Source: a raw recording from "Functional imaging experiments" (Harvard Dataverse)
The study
Two-photon imaging of one mushroom body output neuron type (MBON03, MBON04 or MBON22) in each of 27 tethered Drosophila, single- or group-housed, to follow activity across five 5-min trials: alone, then before, during, 1 h and 2 h after a second fly enters the arena.

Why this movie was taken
It is the control trial (1 of 5) for one fly, alone, 10 min after mounting. The fly, an adult female (group-housed, inferred from the label "gro"), is head-fixed on an air-supported ball. MBON22 (MBON-calyx) neurites express GCaMP6s and tdTomato. Three panels show one field: top, green, GCaMP6s (calcium); middle, GCaMP6s dF/F, black (0 or less) through purple and orange to pale yellow (1 or more), with F0 each pixel's 20th percentile in this movie and dim pixels damped; bottom, magenta, tdTomato, calcium-insensitive. Single plane, orientation unknown, 0.386 µm/pixel. 300 frames, 1.00 s apart, each the mean of 8 raw frames, rigidly aligned on tdTomato and smoothed; exposed edges are filled by reflection. No timed stimulus; walking is not shown. Focal drift, deformation and bleaching are uncorrected, so changes shared with tdTomato may not be calcium. The authors excluded the first minute because scanning onset might affect fluorescence.

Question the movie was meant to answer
With no second fly present, does calcium in MBON22 neurites change over 5 min, and if so when and where?

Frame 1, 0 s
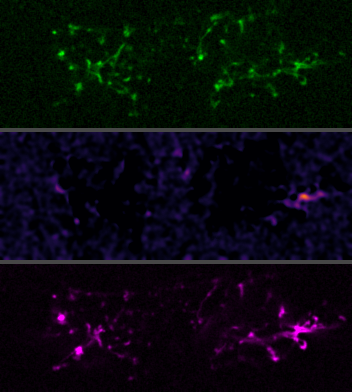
MBON22 is a mushroom body output neuron whose dendrites branch in the calyx, where projection neurons carrying mainly olfactory information synapse onto Kenyon cells. Kenyon cells also release transmitter there directly onto MBON22 [PMC6063995], so it samples the structure at its entrance, whereas most other MBONs collect Kenyon cell output in the lobes. Its dendrites extend to the posterior pedunculus and ventral lateral horn as well [PMC4273437]. When synaptic input depolarizes a neurite, calcium enters and GCaMP6s brightens within a fraction of a second, then fades over a second or more. tdTomato reports only how much neurite lies in the plane. This trial asks how much the neuron fluctuates without a companion, the baseline for judging any social response.

The plane cuts two groups of thin, beaded branches, so many isolated spots are probably parts of connected neurites. Whether the groups are two hemispheres or two territories on one side cannot be told here. Almost the whole arbor starts at the low end of its range for this movie, with dF/F near zero. A thick branch in the larger group shows roughly 0.6, but tdTomato is exceptionally bright there and GCaMP6s is not high relative to it. More of the branch in the plane explains that better than local calcium.

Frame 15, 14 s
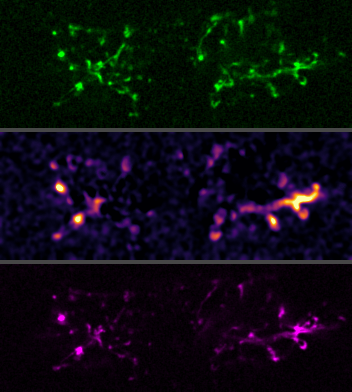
Calcium probably climbs through nearly the whole labelled arbor and stays up, although dF/F displays only part of it. Outer neurites lead: in the two swellings at the far edge of the smaller group, and in the thick branch, curled neurite and terminal swelling of the larger one, GCaMP6s relative to tdTomato dips for about 2 s, then roughly triples to a peak near 13-14 s. There dF/F reaches about 1. The middle, inner, upper and lower neurites of both groups brighten more slowly, by about 50% at 14 s. Many inner ones still look dark in dF/F because they started below the F0 chosen for this movie.

tdTomato keeps nearly the same cross-section and dims slightly, so depth cannot produce the rise. Lasting many seconds, it outlives a single GCaMP6s transient and suits repeated or sustained input, perhaps arousal or a visual response to the laser. Because nearly every neurite joins in just after scanning begins, an onset effect on the fluorescence remains possible, although outer neurites rising earlier and further makes a purely uniform one less likely.

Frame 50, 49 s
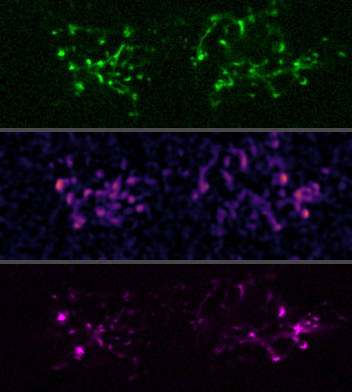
MBON22's outer neurites lose part of their early calcium rise and settle at an intermediate level, while the rest of the arbor reaches a plateau and holds it. GCaMP6s relative to tdTomato falls by about a quarter in the outer swellings, thick branch and curled neurite between 14 and 25 s, in step in both groups, then varies around that level to 49 s. The middle, inner, upper and lower neurites finish climbing by about 18 s and change little afterwards. Calcium entry therefore probably stays raised in both sets, with an extra early component only in the outer one.

Depth changes are superimposed on this. At 18-21 and 26 s tdTomato weakens in the middle of the smaller group and strengthens in the thick branch and the upper and lower neurites. The thick branch's resurgence at 26 s is therefore mostly more neurite in plane. By 49 s tdTomato shows a different cross-section, with an oblique branch to a terminal swelling more visible and the process beyond the lower swelling fading in both channels. All this falls within the minute the authors excluded.

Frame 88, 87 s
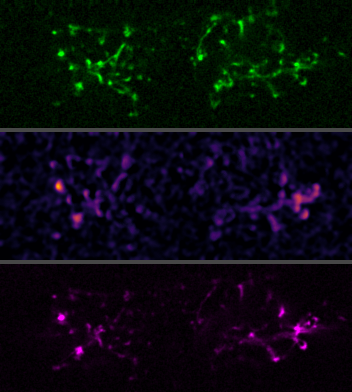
MBON22's outer neurites probably lose calcium and regain it after the excluded first minute, and they do so together in both groups. The outer swellings, thick branch and curled neurite fade from about 60 s, are near zero dF/F at 74-81 s and brighten again at 87 s. tdTomato in the swellings barely changes, and GCaMP6s relative to tdTomato drops by about 30% by 81-83 s, then recovers by 87 s. Shared input, or one cell supplying these branches, would explain such matching far apart. Scanning onset cannot account for a recovery this late.

The remaining neurites behave differently. The middle of the smaller group and the inner neurites of the larger one brighten at 70-74 and 80-82 s, but tdTomato rises there by a similar proportion, so these are changes in how much neurite lies in the plane. Relative to tdTomato, their calcium is almost flat throughout. No arbor-wide rise is visible. The apparent exchange between inner and outer neurites therefore mixes two processes, calcium in the outer set and depth in the inner one.

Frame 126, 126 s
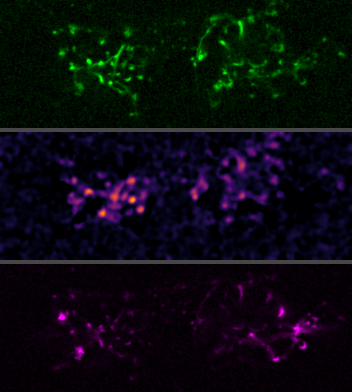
MBON22's outer neurites probably drop to a low-calcium state here, several seconds before the inner ones light up. After falling by 92-93 s they recover partly, then dim abruptly between 113 and 117 s. The swellings of the smaller group and the thick branch, curled neurite and terminal swelling of the larger one fade together, by about 30% relative to tdTomato, and stay low to 126 s. tdTomato in the swellings changes by only a few percent, so calcium falling in a shared source of input, or in one cell supplying both groups, explains this better than depth.

The later brightening has another cause. At 126 s the middle of the smaller group reaches about dF/F 0.6-0.7 and upper and inner neurites of the larger group rise less. tdTomato climbs there too, with small spots and short curved processes appearing, while the process beyond the lower swelling fades. GCaMP6s relative to tdTomato is nearly unchanged in these neurites, so the plane has moved onto them, perhaps because the fly moved. Their calcium looks steady throughout the interval.

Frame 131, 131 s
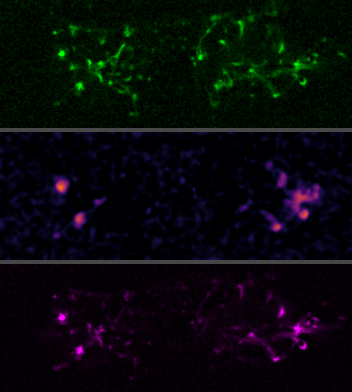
MBON22's outer neurites now take in calcium quickly while the rest of the arbor begins to lose it. From about 128 s the two outer swellings, thick branch, curled neurite and terminal swelling brighten together, and GCaMP6s relative to tdTomato almost doubles between 126 and 131 s. tdTomato in the swellings stays nearly constant, so neurite entering the plane cannot explain their rise. Its speed and its presence in both groups suit a burst of shared input, or activity of one cell supplying these branches.

The inner neurites combine depth with calcium. Their peak of about dF/F 1 at 127 s is accompanied by an equally strong tdTomato peak, so it mainly shows more neurite in plane. As the plane returns by 131 s the small inner spots weaken, and the process beyond the lower swelling and the curled neurite become clearer. GCaMP6s in the inner, upper and lower neurites nevertheless falls about 20% further than tdTomato, so their calcium probably drops as well. Opposite changes argue against a common depolarization and could reflect two labelled cells, or compartments with different input.

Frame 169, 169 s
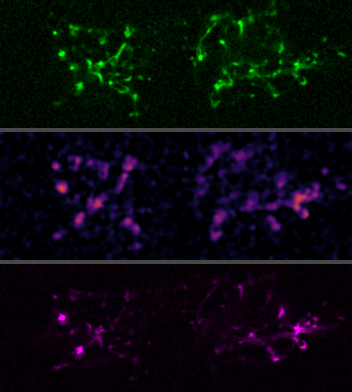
Most MBON22 neurites first lose calcium and then recover it, while the outer ones follow a different course. The outer swellings, thick branch and curled neurite peak near 132-135 s and stay high to 149 s. Over the same period the middle, inner, upper and lower neurites of both groups dim to their lowest level since the first seconds of scanning. From about 151 s they brighten together, and by 161 s GCaMP6s relative to tdTomato has risen by more than half, a level still held at 169 s. tdTomato shows almost the same cross-section at 150 and 169 s, including the process beyond the lower swelling and the curled neurite, so depth explains little of this rise.

The outer neurites fall by about a third between 149 and 160 s and regain part of that by 169 s. They therefore do not drive the recovery elsewhere. Over ten seconds or more, a change of this kind suits sustained input or release from inhibition, perhaps linked to arousal or walking, which cannot be checked here. Opposite courses in intermingled neurites could mean two labelled cells, or branches with separate input.

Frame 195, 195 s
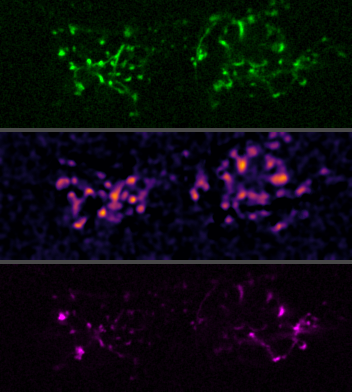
MBON22's widespread calcium recovery holds through this interval, while its outer neurites fluctuate on top of it. GCaMP6s relative to tdTomato stays within about 10% in the middle, inner, upper and lower neurites of both groups. Their brightening at 178-180 s and again by 195 s, when parts reach about dF/F 0.7-0.8, comes with more tdTomato in the same places, and their dimming at 182 s comes with less. These swings therefore mostly follow the plane, which at 195 s shows extra small spots among the inner neurites and less of the thick branch and of the process beyond the lower swelling.

The outer swellings, thick branch, curled neurite and terminal swelling probably do change their calcium. Relative to tdTomato they fall by about a quarter by 178 s, recover by 182-185 s, dip again at 186 s and return by 190 s, in step in both groups. tdTomato in the swellings stays close to constant. Repeated short bouts of input to these branches would fit, although the dips coincide with movements of the plane, so their exact size is uncertain.

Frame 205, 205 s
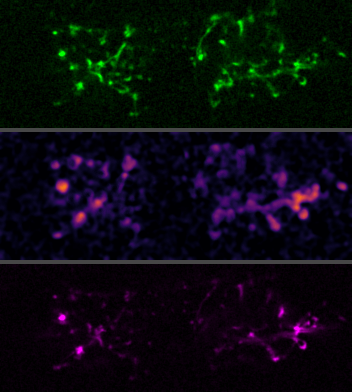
MBON22's outer neurites probably produce two short calcium rises within ten seconds, while the inner and upper neurites come and go with the plane. The outer swellings, thick branch, curled neurite and terminal swelling brighten together at 197-198 s, dim by 200-202 s and brighten again at 205 s. GCaMP6s relative to tdTomato rises, falls and rises by about 30%, and tdTomato in the swellings changes by only a few percent. Rises and losses over a few seconds are within the reach of GCaMP6s, so brief bouts of shared input are plausible.

The inner and upper neurites seen at 195 s are weak by 197 s, return at 200 s in almost the same spots and relative strengths, and fade by 205 s. tdTomato rises and falls with them and their GCaMP6s relative to it stays flat, so the same depths are being revisited. At 205 s the process beyond the lower swelling, the curled neurite and a branch running inward from the thick branch are in plane again, which exaggerates the outer rise in dF/F. Walking or abdominal movement could drive the shifts, but neither is visible.

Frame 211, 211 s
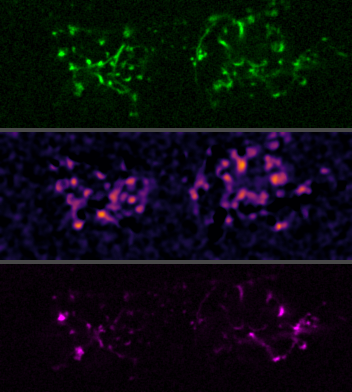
MBON22's outer neurites probably reach another calcium peak and then start to decline, as the plane moves onto the inner neurites again. The outer swellings, thick branch and curled neurite stay bright through 208 s and peak at 209 s together with the terminal swelling and a bright upper neurite. By 211 s GCaMP6s relative to tdTomato has fallen by about a quarter in this set, while tdTomato in the swellings hardly changes. The peak is therefore probably calcium shared by branches of both groups, not just an intermediate depth that happens to include them.

The upper and inner neurites reach about dF/F 0.6-0.8 by 211 s, but tdTomato increases there as well and GCaMP6s relative to it stays flat. For them, movement through depth is enough. tdTomato also shows the branch running inward from the thick branch fading, the curled neurite shrinking to a spot, the process beyond the lower swelling weakening and a thin link toward the terminal swelling appearing. Depth therefore exaggerates the outer loss in dF/F without accounting for all of it.

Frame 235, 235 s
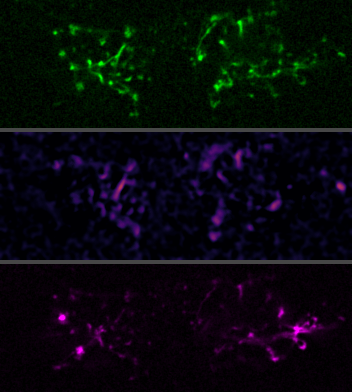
MBON22's outer neurites sink to their lowest calcium since scanning began, while the rest of the arbor stays at its earlier level. The outer swellings, thick branch, curled neurite and terminal swelling dim together from about 212 s, and by 230-233 s GCaMP6s relative to tdTomato is well under half its value at 211 s. Their tdTomato remains bright. At 235 s tdTomato again shows the branch running inward from the thick branch, the curled neurite and the process beyond the lower swelling, much as in the outer view at 205 s. Yet the swellings and thick branch stay near zero dF/F, so lower calcium explains the loss far better than depth.

The inner and upper neurites fall to about dF/F 0.3 by 215 s, return in nearly the same spots at 223 s and fade through 231 s. tdTomato tracks them and GCaMP6s relative to it is almost flat, so these are revisited depths. Their steadiness also argues against general GCaMP6s bleaching as the cause of the outer fall. Input to the outer branches has probably been withdrawn or inhibited.

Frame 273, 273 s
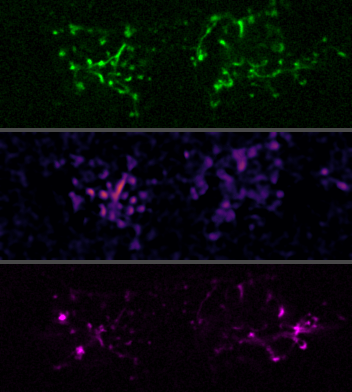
MBON22's outer neurites probably recover calcium and lose it again, still without an arbor-wide response. They flash first: GCaMP6s relative to tdTomato nearly doubles from 235 to 237 s in the outer swellings and thick branch of both groups and is back near its starting level by 239 s, while tdTomato in the swellings is unchanged. A slower climb follows to a peak at 251-253 s, more than double the 235 s level, then a decline to a low level again by 273 s. Recovery this strong rules out bleaching as the cause of the dark outer neurites at 235 s and suggests input arriving in bouts.

The inner and upper neurites of both groups reach about dF/F 0.6-0.7 by 248 s, are weak at 254-260 s, brighten by 267 s and differ in pattern at 273 s. tdTomato strengthens and weakens in the same neurites, and GCaMP6s relative to it varies by only about 10%, so depth is enough to explain them. The thick branch stays near zero at 273 s despite bright tdTomato, which argues against uniform activation.

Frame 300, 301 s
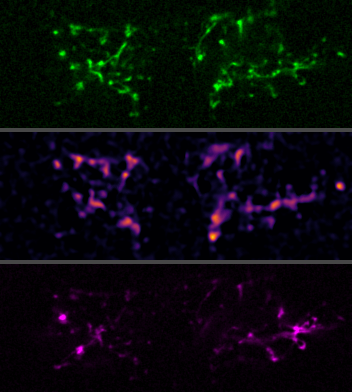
MBON22 ends the trial with calcium still changing in its outer neurites and nearly steady elsewhere. The outer swellings, thick branch and curled neurite are low at 275-276 s, rise to almost double by 284-287 s relative to tdTomato, and partly fall back by 295-301 s. Their return shows that these neurites can still respond, so bleaching does not explain their weak dF/F at 301 s.

The upper neurites of the smaller group and the arc and lower neurites of the larger one are strong at 277 s, give way to inner neurites at 283 s and reappear at 301 s with much the same outlines, reaching about dF/F 0.9 in the lower ones. tdTomato increases with them and GCaMP6s relative to it hardly changes, so the plane has probably settled at another depth or tilt.

Across the trial, the labelled neurites behave as two sets spanning both groups. The tdTomato-rich outer set rises and falls about threefold. The rest changes mainly at the start and in a dip and recovery around 128-165 s. Whether the sets are separate cells or compartments of MBON22 cannot be settled here.

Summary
MBON22 dendrites branch in the calyx, where projection neurons bring mainly olfactory input to Kenyon cells, which also synapse directly onto MBON22 [PMC6063995]. When input depolarizes a neurite, calcium enters and GCaMP6s brightens; tdTomato shows which neurites lie in the plane. Compared with tdTomato, the labelled neurites form two sets, each present in both groups. The tdTomato-rich outer set (two swellings, thick branch, curled neurite, terminal swelling) rises and falls in unison: up to a peak by 13-14 s, partly down by 25 s, low at 81-83 s, low again at 115-127 s, nearly doubled by 131 s, high with brief dips to 211 s, lowest at 230-233 s, raised near 252 s, low at 275 s and partly recovered by 287 s. The inner, upper and lower neurites climb over the first 18 s and hold steady to 127 s. They dim by about a third to 150 s, recover by 161-169 s and then stay nearly flat. Their many brighter and darker views (126-131, 195-211, 241-254 and 301 s) mostly follow tdTomato, so they show tissue moving through depth.

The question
Yes, calcium in the labelled neurites probably does change while the fly is alone. After the first minute the outer set varies about threefold, in both groups at once, while tdTomato in its swellings stays nearly constant. Frames with closely matching tdTomato views, such as 197 and 231 s, differ about threefold in these neurites. The remaining neurites show one clear episode, a dip from 128 to 150 s and recovery by 161-169 s, with nearly the same tdTomato view at 150 and 169 s. The rise in the first 18 s is strong but lies in the excluded minute; the fly's next trial began without a similar one. One fly, one plane and no walking record leave the cause open and cannot show whether being alone matters.

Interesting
1. Two neurite sets carry nearly independent calcium signals. The tdTomato-rich set matches itself across the two groups almost perfectly (r = 0.97 after the first minute) and the rest does too (r = 0.93), but the sets are weakly opposed (r about -0.3). The same division recurs in the trials before and just after the second fly enters. Confidence is high for the division, low for its cause: two labelled cells with different reporter levels, perhaps one not MBON22, or two compartments of one cell. Single-cell labelling and synaptic marker staining would separate these.

2. From 128 to 150 s the outer set is high while the rest dims, and as the rest recovers the outer set declines. Inhibition or competing inputs could produce this. Confidence is moderate for the opposite changes, low for a link, since it happens once. Activating one set while imaging the other would test it.

3. The same inner and outer views recur, sometimes within seconds (195-205 s), so the brain probably shifts between preferred positions. Walking, proboscis or gut movements could drive this, and the outer set's calcium might follow the same behaviour. Confidence is moderate for movement, low for cause. Synchronized behaviour video with volumetric imaging would test it.

